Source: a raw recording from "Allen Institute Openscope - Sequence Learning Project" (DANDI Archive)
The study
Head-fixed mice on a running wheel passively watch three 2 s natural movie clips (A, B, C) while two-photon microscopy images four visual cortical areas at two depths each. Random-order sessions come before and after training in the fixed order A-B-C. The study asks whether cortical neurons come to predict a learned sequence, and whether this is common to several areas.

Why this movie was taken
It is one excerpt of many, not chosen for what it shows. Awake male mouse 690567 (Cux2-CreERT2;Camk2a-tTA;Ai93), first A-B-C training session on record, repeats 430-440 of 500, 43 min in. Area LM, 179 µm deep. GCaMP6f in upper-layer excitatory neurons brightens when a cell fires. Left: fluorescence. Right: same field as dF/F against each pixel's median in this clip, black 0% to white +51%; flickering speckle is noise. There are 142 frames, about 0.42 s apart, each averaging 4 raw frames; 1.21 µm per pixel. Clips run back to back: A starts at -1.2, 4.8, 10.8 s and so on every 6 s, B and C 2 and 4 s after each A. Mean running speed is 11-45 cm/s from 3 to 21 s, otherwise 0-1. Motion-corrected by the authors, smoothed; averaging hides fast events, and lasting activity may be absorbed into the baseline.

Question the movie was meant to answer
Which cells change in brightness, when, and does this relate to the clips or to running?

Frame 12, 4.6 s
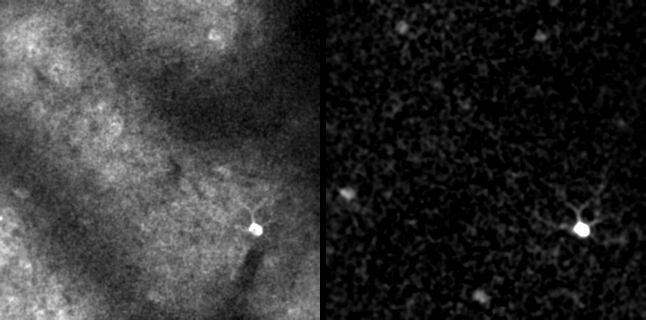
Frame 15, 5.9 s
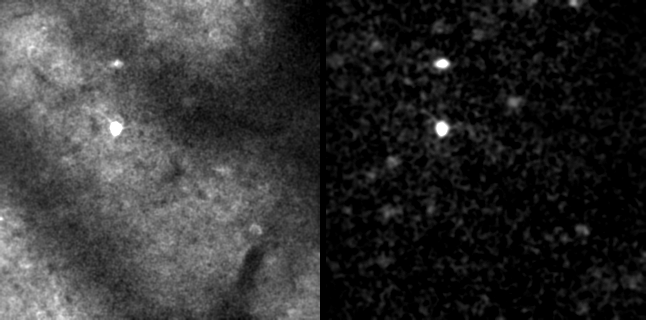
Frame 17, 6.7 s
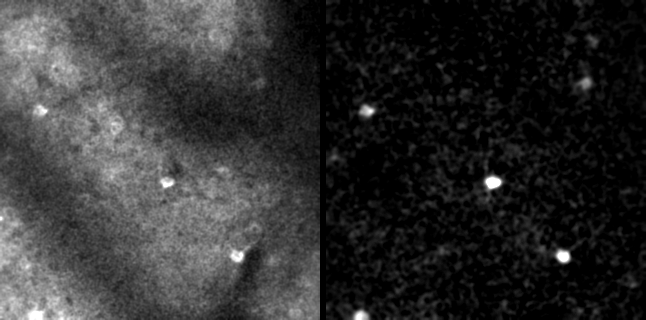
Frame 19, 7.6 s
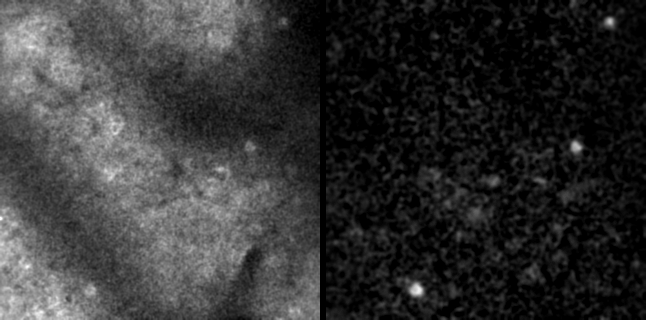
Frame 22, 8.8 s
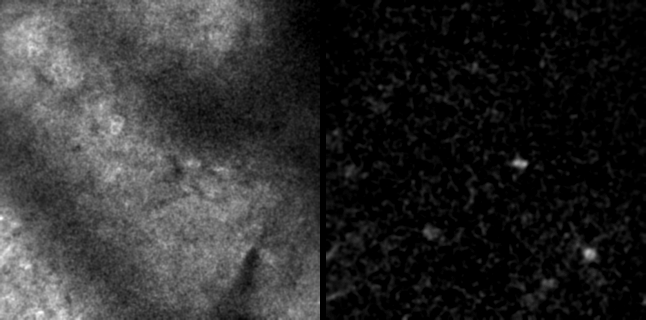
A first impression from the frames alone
Two B cells at different B phases fade out together, and both were already active before running. Seen: the two-lobed cell fires strongly late in the first four B clips (2.5, 8.4, 14.7, 20.6 s), then is faint or absent; its two lobes are only weakly visible at 50.5 s. The lower-left soma fires early in the same four B clips (1.7, 7.6, 13.5-13.9, 19.4 s). It is not evident in the B frames shown at 25.2, 43.3, 43.8 and 55.5 s. Both responded in the first B, before running took hold near 3 s, so running speed alone does not fit. Inference: a slow variable that leads running and falls afterwards, such as arousal, or slow adaptation, may gate B responses, while early-C and vessel-tip cells stay strong. Focus drift is the main rival.

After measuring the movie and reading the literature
Two movie-responsive neurons quieten together after a run
Two mouse visual-cortex neurons that respond to different moments of the same movie clip answered it clearly in the four repeats just before and during a run and weakly in the six repeats afterwards, probably because the mouse's alertness changed, although only one such change was recorded and chance cannot be excluded.

What could not be tested comes first. There is one running bout, no pupil trace and no other running movie, so cause is inferred.

Two upper-layer LM neurons were followed through ten repeats of clip B. The two-lobed cell responds late in the clip and the lower-left cell early. Both respond clearly in 4 of 4 early repeats (dF/F 0.32-0.53 and 0.22-0.37, noise about 0.03) and fall to about a fifth in the next six, without vanishing. One of the four strong repeats precedes recorded running. The observation is confirmed, including on frames the first reader did not see.

Processing is unlikely to have made it. Shifts are at most 0.11 px and fine texture around the cells is unchanged, while the same measure falls clearly between sessions at different depths. Results hold across ROI sizes and neuropil correction. Averaging four contiguous raw frames leaves no gaps, so it cannot delete a response, but it does move apparent peak times; no latency claim is made. The median baseline is common to early and late frames. The one-minute excerpt is the real limit.

Two recordings of the same mouse, one day before and three days after and almost wholly still, contain both cells. Neither cell exceeds 0.10 outside the B window in any of the three movies. There they respond strongly only in 3 of 15 and 4 of 15 full B clips, independently of each other. The late epoch is compatible with that still condition; the run of four is the unusual part. The contrast is firm for the two-lobed cell (p = .014) and borderline for the other (p = .057), and depends on threshold.

The decline is not special to B. Early responses exceed late ones in 10 of 12 B, 14 of 17 A and 9 of 14 C cells, and active cells per frame fall from 4.1 to 1.7. This favours a general state effect over a gate on B, and partly contradicts the first reader's contrast with other cells. The whole field was not more active before running, which weakens the idea that arousal led the run. Once selection is allowed for, the clustering of best repeats in the first four gives p between .016 and .38 by criterion; chance alignment of this pair remains a serious rival.

Running is already known to raise response reliability in visual areas including LM (PMC8967903), and repeat similarity of natural-movie responses depends on pupil and running (PMC9481246). Arousal signals rise before walking (PMC5105162). What is left is a single-cell example with two still days for comparison. Regressing all 500 repeats on pupil and speed would settle it.

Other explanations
1. Sparse trial variability that lines up by chance, about 25%. For: in still sessions the cells succeed independently (r .09 and -.21). After allowing for choosing cells, the number of cells with their best four repeats in the first four is 4 of 43 (p = .016) or 2 of 44 (p = .076) depending on the criterion; allowing any four-repeat block gives p = .09 or .38. Against: the decline is also seen across A and B cells.
2. Slow decline or adaptation unrelated to running, about 6%. For: activity falls over the minute. Against: about 430 repeats already shown; strong responses occur mid and late in still clips.
3. Focus drift or motion, 2-3%. Against: checks. The raw brightness falls 2-3%, far less than the response loss.
4. A gate specific to B, or a fixed assembly, about 2%. Against: A and C cells decline too; no covariation in still sessions.
5. Changed gaze with running: not testable; could be part of the state effect.

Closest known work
Nearest: PMC8967903 (passages read). Allen two-photon data including LM and Cux2 mice; running improves single-neuron reliability. Same direction, area and mouse line; differs in being population-level with reliability on gratings. Left as new: one example of two movie-tuned LM cells followed through one running bout and two still days.
PMC9481246 (passages read): similarity between natural-movie repeats in V1 depends on pupil and running; population electrophysiology.
PMC8397750 (passages read): V1 natural-movie episodes with stable timing and unstable gain over weeks; leaves the role of behaviour in heterogeneous gain unclear.
PMC5105162 (passages read): arousal signals rise before walking.
PMC13082715 (passages read): locomotion selectively alters stimulus responses.
PMC9020820 (abstract only): state and movie responses in dLGN.

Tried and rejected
Focus drift, lateral motion and neuropil bleed: rejected.
Loss specific to B cells: rejected, A cells decline at least as much.
Fixed B assembly: not supported. No covariation in still sessions; joint strong responses 0 of 15 still-session clips at thresholds .10 and .12, but 2 of 15 at .08.
Covariation within state: r = .84 (p = .008), .79 without B5, .94 in the four early clips, only .33 in B6-B10; too few repeats to rely on.
Earlier latency when still: withdrawn as frame sampling.
Uniform gain on every cell: not supported; 1 of 12 B, 2 of 17 A and 2 of 14 C cells are more than twice as strong late.
A cells firing in first and third A clips, for example (116,63) and (237,256): could follow speed or chance; not pursued.
Still control movies: 0 first-four cells in three, but one has only 2 reliable cells.

